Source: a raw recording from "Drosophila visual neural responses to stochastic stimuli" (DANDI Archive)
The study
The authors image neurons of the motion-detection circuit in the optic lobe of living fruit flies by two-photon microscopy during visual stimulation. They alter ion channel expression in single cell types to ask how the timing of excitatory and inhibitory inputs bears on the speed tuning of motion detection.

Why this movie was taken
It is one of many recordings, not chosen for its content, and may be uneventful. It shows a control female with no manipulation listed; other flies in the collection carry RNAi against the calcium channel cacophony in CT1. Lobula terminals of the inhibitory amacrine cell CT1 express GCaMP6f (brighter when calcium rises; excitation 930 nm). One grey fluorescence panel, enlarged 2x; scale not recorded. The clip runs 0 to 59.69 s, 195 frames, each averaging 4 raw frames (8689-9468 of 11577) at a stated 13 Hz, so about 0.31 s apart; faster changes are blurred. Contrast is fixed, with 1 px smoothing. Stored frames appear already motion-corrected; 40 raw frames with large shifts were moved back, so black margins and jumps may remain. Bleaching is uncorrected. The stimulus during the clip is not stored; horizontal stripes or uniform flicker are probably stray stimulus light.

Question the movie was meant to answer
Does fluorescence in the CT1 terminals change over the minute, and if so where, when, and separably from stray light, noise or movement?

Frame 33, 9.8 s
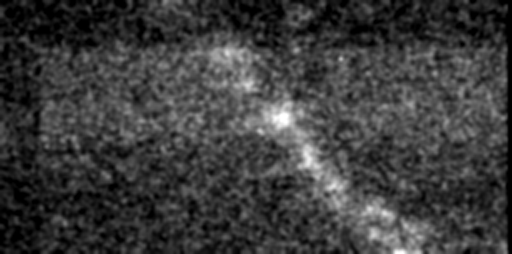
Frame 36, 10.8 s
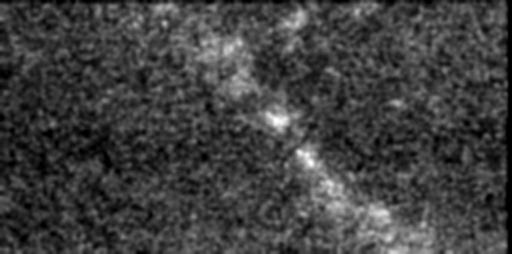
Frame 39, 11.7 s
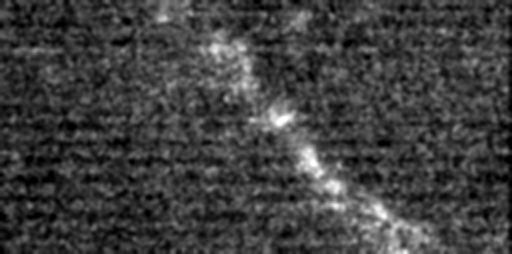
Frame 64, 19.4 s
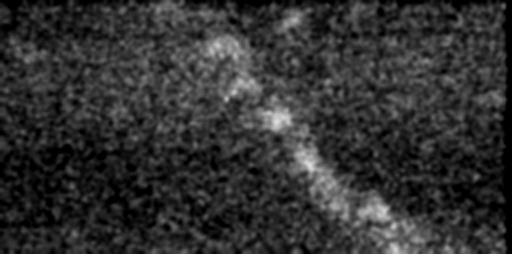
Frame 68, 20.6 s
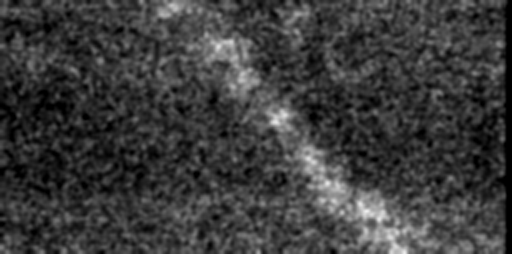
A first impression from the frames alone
CT1 landmarks stay in register during the large displacements, which is awkward for the idea that motion correction slipped. A true slip along the row should carry the brightest terminal along with the empty margins. At 27.4 and 47.4 s the compact mid-row terminal still sits in its usual place, with the gap to its neighbour kept. At 27.4 s the margin is almost black, so undisplaced raw frames probably contributed little. The same two sides empty every time, whereas slips along a repeating row might be expected to go both ways. A real, stereotyped brain or head movement that was correctly compensated would give both features, and its restriction to stripe-free light could then be a visually evoked behaviour. This weakens the notes' preferred reading but does not overturn it. Registering noisy frames to a template can recreate the template's bright spots, and a stray-light edge could bias the shift to one side. The absence of shifts in three brighter flies still favours misalignment.

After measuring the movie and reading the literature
Picture jumps are alignment errors, not brain movement
The row of nerve terminals stays in place when the picture jumps, but in all seven frames that allow the test the true side edge of the scanned field also stays in place beside it, so alignment software, not the brain, most likely moved.

Three tests could not be completed: the uncorrected recording is not available, the vertical position cannot be read because the bottom edge usually lies out of view, and I could not reproduce why the error is always to one side.

The first reader saw that CT1 terminals keep their places while the picture loses its top and left sides, and argued that this is awkward for failed motion correction and fits a real, stereotyped movement. The observation is right. Three landmarks lie a median 1.4-2.2 px from their usual places in the seven fully displaced frames, against 1.0 px in ordinary ones, and only top and left empty. The inference fails, because the record says 40 raw frames were moved back. A slipped frame that has been moved back must show the row in place and a black corner.

What separates the ideas is the edge of the scanned field. If the brain had swung up and left, putting the row back would carry the right edge out of the picture. If only software erred, edge and terminals keep their distance. In 7 of 7 fully displaced frames the dark right border stays: its edge lies at 252.6-253.2 px against 253.0 +/- 0.9 in ordinary frames, and 112.3 +/- 0.8 px from the terminals against 113.1 +/- 1.0. Shifting ordinary frames by 5 px removes it every time.

Averaging and clipping could have faked this, so I checked. Each frame averages four raw frames, and one undisplaced frame would still look black. The margins allow at most one, so at least three of four were displaced. A real movement then predicts a border brightness of at least 34 units; 1.1-4.3 were measured. The 11 partial frames cannot be used this way, so three of seven bouts are judged by likeness only.

The direction agrees: displacements lie at 47-55 degrees in ten measured frames, the row resembles itself best at 48, and a line of terminals is poorly anchored along its length. Light below the middle of the field is weaker in displaced frames, but four ordinary frames share this. Added bands can make one type of registration slip similarly, another never slipped, and some bands gave the opposite direction. Stray light as the trigger is therefore untested inference.

None of five other flies shows large displacements. The paper could not be read. The nearest method opened, moco, does not describe this in the passages read. No behaviour needs explaining here.

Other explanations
(a) Real brain or head movement, correctly compensated (first reader). For: one direction, landmarks in register, fewer stripes. Against: in 7 of 7 full frames the field edge stayed when it should have left; direction equals the row axis. About 2%.
(b) Real movement left uncorrected in storage and moved back afterwards: excluded by the same edge test. About 1%.
(c) The dark right border is unrelated to the scanned field's edge, for example imposed after shifting, which would void the test. Against: width varies between frames and movies and covaries with row offsets in ordinary frames (r = 0.46). In its favour: it did not covary with the top edge (r = 0.10). About 2%.
(d) A real vertical movement with a false horizontal one: not directly tested, but needs two coincident causes. Under 1%.
(e) Noise registered to a template recreates the landmarks: not needed; three separate landmarks agree and peak contrast is equal (176 against 173 units).

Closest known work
Nearest opened: PMC4754735 (moco; passages), rigid registration minimising squared difference averaged over the overlap. Same: that cost, coded here, slips along the row when bands are added. Differs: the passages read do not describe such slips, and nothing shows that the authors used moco. Nothing biological is left as new; what remains is a diagnosis of these frames.
PMC8371135 (passages): two-photon imaging of the fly motion pathway, paper includes CT1; frames registered by cross-correlation or RASL. Differs: no slip described in what was read.
PMC10103069 (passages): retinal muscles move the fly retina with visual motion. Differs: retinal, no lobula displacement in what was read.
PMC6197219 (passages): nerve cord deforms during fly behaviour. Differs: real, deforming motion in other tissue.
PMC12121936 (passages): axial shifts in subcellular two-photon data. Differs: axial.
PMC7515906 (not opened, abstract only): filters for visual stimulation during imaging.

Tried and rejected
Against or not for my reading:
- Plain cross-correlation with noise and bands: no slip in any condition. Normalised correlation slipped only with the strongest bands, mostly in the opposite direction.
- Bands over the top rows gave down-right slips, opposite to the observed side; mid-bright, low-dark bands gave up-left slips in 7-28%.
- The displaced frames themselves fit better in register than at the slipped position, 11 of 11; corners are missing and four raw frames are averaged, so the test is weak.
- Shift lengths do not match self-similarity peaks: no hopping between terminals.
- Right border did not covary with the top edge in ordinary frames (r = 0.10).
- Bottom edge as a vertical test: dimmed below 0.7 in 1 of 7 full frames, against 5.6% of ordinary ones, and not on the right side; not informative.
- Four ordinary frames (5, 25, 57, 160) have the same low-minus-middle light without displacement.
- Withdrawn: the 11 partial frames as support for the edge test.

